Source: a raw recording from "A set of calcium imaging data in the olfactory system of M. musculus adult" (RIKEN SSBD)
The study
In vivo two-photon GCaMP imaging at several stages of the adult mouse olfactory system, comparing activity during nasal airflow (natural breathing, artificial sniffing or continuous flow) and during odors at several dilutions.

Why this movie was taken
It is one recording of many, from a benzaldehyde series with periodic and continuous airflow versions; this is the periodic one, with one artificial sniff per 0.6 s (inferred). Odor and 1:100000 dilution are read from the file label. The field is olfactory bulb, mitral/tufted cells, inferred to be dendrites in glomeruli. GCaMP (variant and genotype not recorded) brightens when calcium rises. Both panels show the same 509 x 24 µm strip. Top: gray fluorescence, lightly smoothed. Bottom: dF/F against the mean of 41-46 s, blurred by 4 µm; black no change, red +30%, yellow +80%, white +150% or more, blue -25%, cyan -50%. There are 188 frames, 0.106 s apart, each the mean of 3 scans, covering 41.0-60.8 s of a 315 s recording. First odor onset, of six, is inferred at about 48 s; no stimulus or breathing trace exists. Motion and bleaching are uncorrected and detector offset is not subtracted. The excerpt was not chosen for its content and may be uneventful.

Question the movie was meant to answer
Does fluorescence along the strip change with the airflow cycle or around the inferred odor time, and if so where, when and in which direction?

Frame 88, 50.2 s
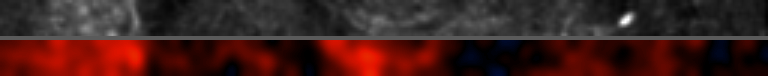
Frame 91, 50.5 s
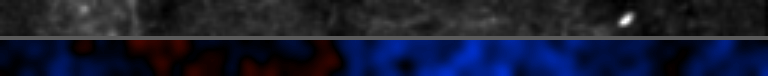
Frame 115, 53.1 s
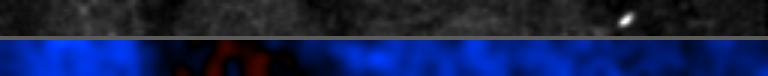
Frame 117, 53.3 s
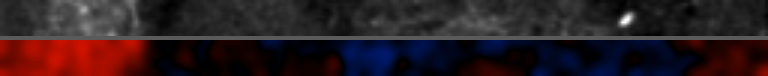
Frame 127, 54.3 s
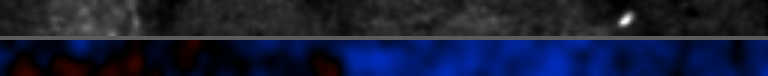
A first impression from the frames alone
The far-half dendrites with the longest odor excitation also stay suppressed longest, revealing a hidden functional boundary. At 49.5-50.0 s the neuropil nearest the gap keeps the strongest odor response, and at 50.2 s it alone holds a clear leftover with an edge deep inside the far half. The same stretch is then the last to regain airflow responses. It is still below its mean at 52.2, 53.3, 53.4, 54.6 and 55.1 s, when much of the neighboring far half is near or above its own mean. The notes treat the main far half as recovered by 53.4 s, so this local lag is unexplained. The match between strong excitation and long suppression suggests after-suppression that scales with local drive, such as receptor adaptation, intraglomerular feedback inhibition or calcium-dependent conductances. A global inhibitory state would not predict it. It could also mean that the far half holds two glomeruli, or one glomerulus with unevenly driven dendritic tufts.

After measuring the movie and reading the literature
Strongest odor stretch ends later, recovers slightly slower
In one strip of mouse olfactory bulb, the stretch with the strongest odor response switches off 60-90 thousandths of a second later than its neighbor and then stays about 2-4 percentage points dimmer for a few seconds, in two of two recordings, but no clear border between the stretches could be shown.

Tests that failed or could not be run come first. The other five odor onsets are absent, so recovery cannot be averaged over trials. No anatomy or receptor-axon image exists, so mechanism and glomerular identity are untested. My control for a hidden boundary came out largely against it: in the periodic movie, activity on the two sides of 276 µm correlates at 0.94 before odor, as inside the far half, while the visible gaps fall to 0.2-0.45. The continuous movie shows a modest dip there (0.63), but 0.80 after odor. The residual component that matched across movies at r = 0.98 is no evidence, because smooth noise without boundaries gives 0.92-0.97. A block statistic does exceed smooth noise in both movies (p = 0.012, 0.04), but its borders were chosen from the same data.

What is seen is simpler. Mitral/tufted dendrites in the far half respond to two odor peaks and then dip. The end beside the dim gap responds most and longest: in 2 of 2 movies its signal falls less between peaks, and its last half-fall is 60-90 ms late. The gray panel, which hardly saturates, shows this, so color clipping is not the cause. The near end also rises 10 and 29 ms late, so in the continuous movie part of the delay may not be specific to offset.

The slow return is small. The first dip is similar along the far half. From 52.3 to 55.3 s the near-gap end is about 2-3 points lower than the middle; against pre-odor level, the difference is -3.9 points (p = 0.0002) and, in the continuous movie, -2.5 (p = 0.047). Of seven late frames checked, four show it and three do not. The late profile repeats across movies at r = 0.95, above all 121 no-odor window pairs (maximum 0.87), which makes chance fluctuation less likely.

Several results oppose drive-scaled suppression. A stretch at 360-400 µm also lags. Early depth scales weakly with drive. Outside the near-gap stretch, the odor-late correlation is only -0.15 in the continuous movie. That movie also has pre-odor lows as deep as the late one and stays low near the gap to the end, partly meeting the reader's refutation condition.

I therefore keep a repeatable unevenness of odor response and recovery in one field, two single trials, and leave the boundary and the mechanism open. The nearest paper opened, PMC6597857, already reports diverse response durations among mitral/tufted cells, even sisters. Only this local offset-and-recovery profile is left as new. The detector offset was not subtracted, which could rescale dip percentages by position.

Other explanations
Forms and mechanisms below overlap, so probabilities do not sum to one.
1. Separate functional units (two or three glomeruli, or distinct tufts), 0.35. For: residual correlations block at about 270 and 354 µm; same-block minus different-block excess beats smooth noise in 2 of 2 movies before odor (p = 0.012 and 0.04), and 2 of 3 windows in continuous but only 1 of 3 in periodic have a clear same-block excess (the third continuous window is weak). Against: borders were chosen from the same data; correlation across 276 µm is 0.94 before odor in periodic, as high as inside, whereas the visible gaps fall to 0.2-0.45; in continuous it dips to 0.63 before odor but is 0.80 after. The r = 0.98 match of the main residual component is not evidence: boundary-free smooth noise gives median 0.92 and 0.97.
2. After-suppression scaling with drive (receptor adaptation, intraglomerular inhibition, Ca conductance), 0.3 as a contributor. For: odor integral vs late level r = -0.77 and -0.58; late profile odor-linked. Against: early depth r = -0.30 and -0.43 only; outside the near-gap stretch pixel r is -0.63 but -0.15 in continuous; 360-400 µm lags without much extra drive by the clipped color integral, though its gray peak is 2.93 vs 2.64 in periodic and 2.68 vs 2.82 in continuous; in continuous the odor integral correlates with the pre-odor level at r = -0.82 and with the level long after at -0.90.
3. Ongoing local fluctuation caught low, 0.15. For: continuous pre-odor lows. Against: profile match above all no-odor pairs.
4. Axial motion, bleaching or display, 0.07. In-plane drift 0.2 px or less; bright body dims 2.0 and 0.8% in the late window. Axial shift untested.
5. One global inhibitory state alone, under 0.05 for the local difference.

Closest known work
Nearest: PMC6597857 (opened in passages). Artificial inhalation with GCaMP; mitral/tufted latencies and durations vary, even among sister tufted cells of one glomerulus; suppression sparse. Same: response duration differs locally. Differs: somata and inhalation-triggered averages; no map of offset and recovery along dendritic neuropil. What is left as new is only that such a map repeats in 2 of 2 recordings of one field.
PMC8059884 (opened in passages): glutamate input to mitral/tufted dendrites adapts and suppresses diversely, and calcium suppression usually has reduced glutamate. Same: input could explain the dip. Differs: no post-odor recovery map in the passages read.
PMC5890244 (opened in passages): sister M72 mitral/tufted cells differ in timing and polarity. Differs: spikes, awake mice.
PMC6397951 (opened in passages): juxtaglomerular onset latency is glomerulus-specific. Differs: interneurons and onsets; here offsets differ more than onsets.
PMC4585128 (opened in passages): habituation for minutes after 30 s odor, mainly peripheral. Differs: long exposure.
PMC3610170, PMC6175855 (opened in passages): glomerular time courses; no matching local recovery in what I read.
PMC8270923 (abstract only): activity patterns within single Xenopus glomeruli, presynaptic.

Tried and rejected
Rejected: the r = 0.98 residual-component match as evidence for compartments (smooth-noise null); display clipping as the source of the late offset (gray panel agrees); a simple fixed lag as the whole offset delay (sniff waves differ by about 5-10 ms; part of the continuous delay, up to 29 ms, is also present at onset); in-plane drift and repeated frames; depth scaling with drive (r -0.30, -0.43); a sharp edge.
Not usable: sniff amplitude in the continuous movie (cycle about 1% before odor); return to a true baseline, because the far half stays about 2-4% low to the end of the main movie and bleaching is not separable.
Could not be run: other five onsets, receptor-axon imaging, anatomy, axial-motion test.
Raw-data handling: three-scan averaging blurs times but is identical along the strip; 4 µm blur softens edges but is much narrower than the 40-60 µm gradient; an unsubtracted detector offset can rescale dF/F by position, so percent differences in the dip are less secure than the half-fall delay; an excerpt with one of six onsets could by chance make a weak lag look general.

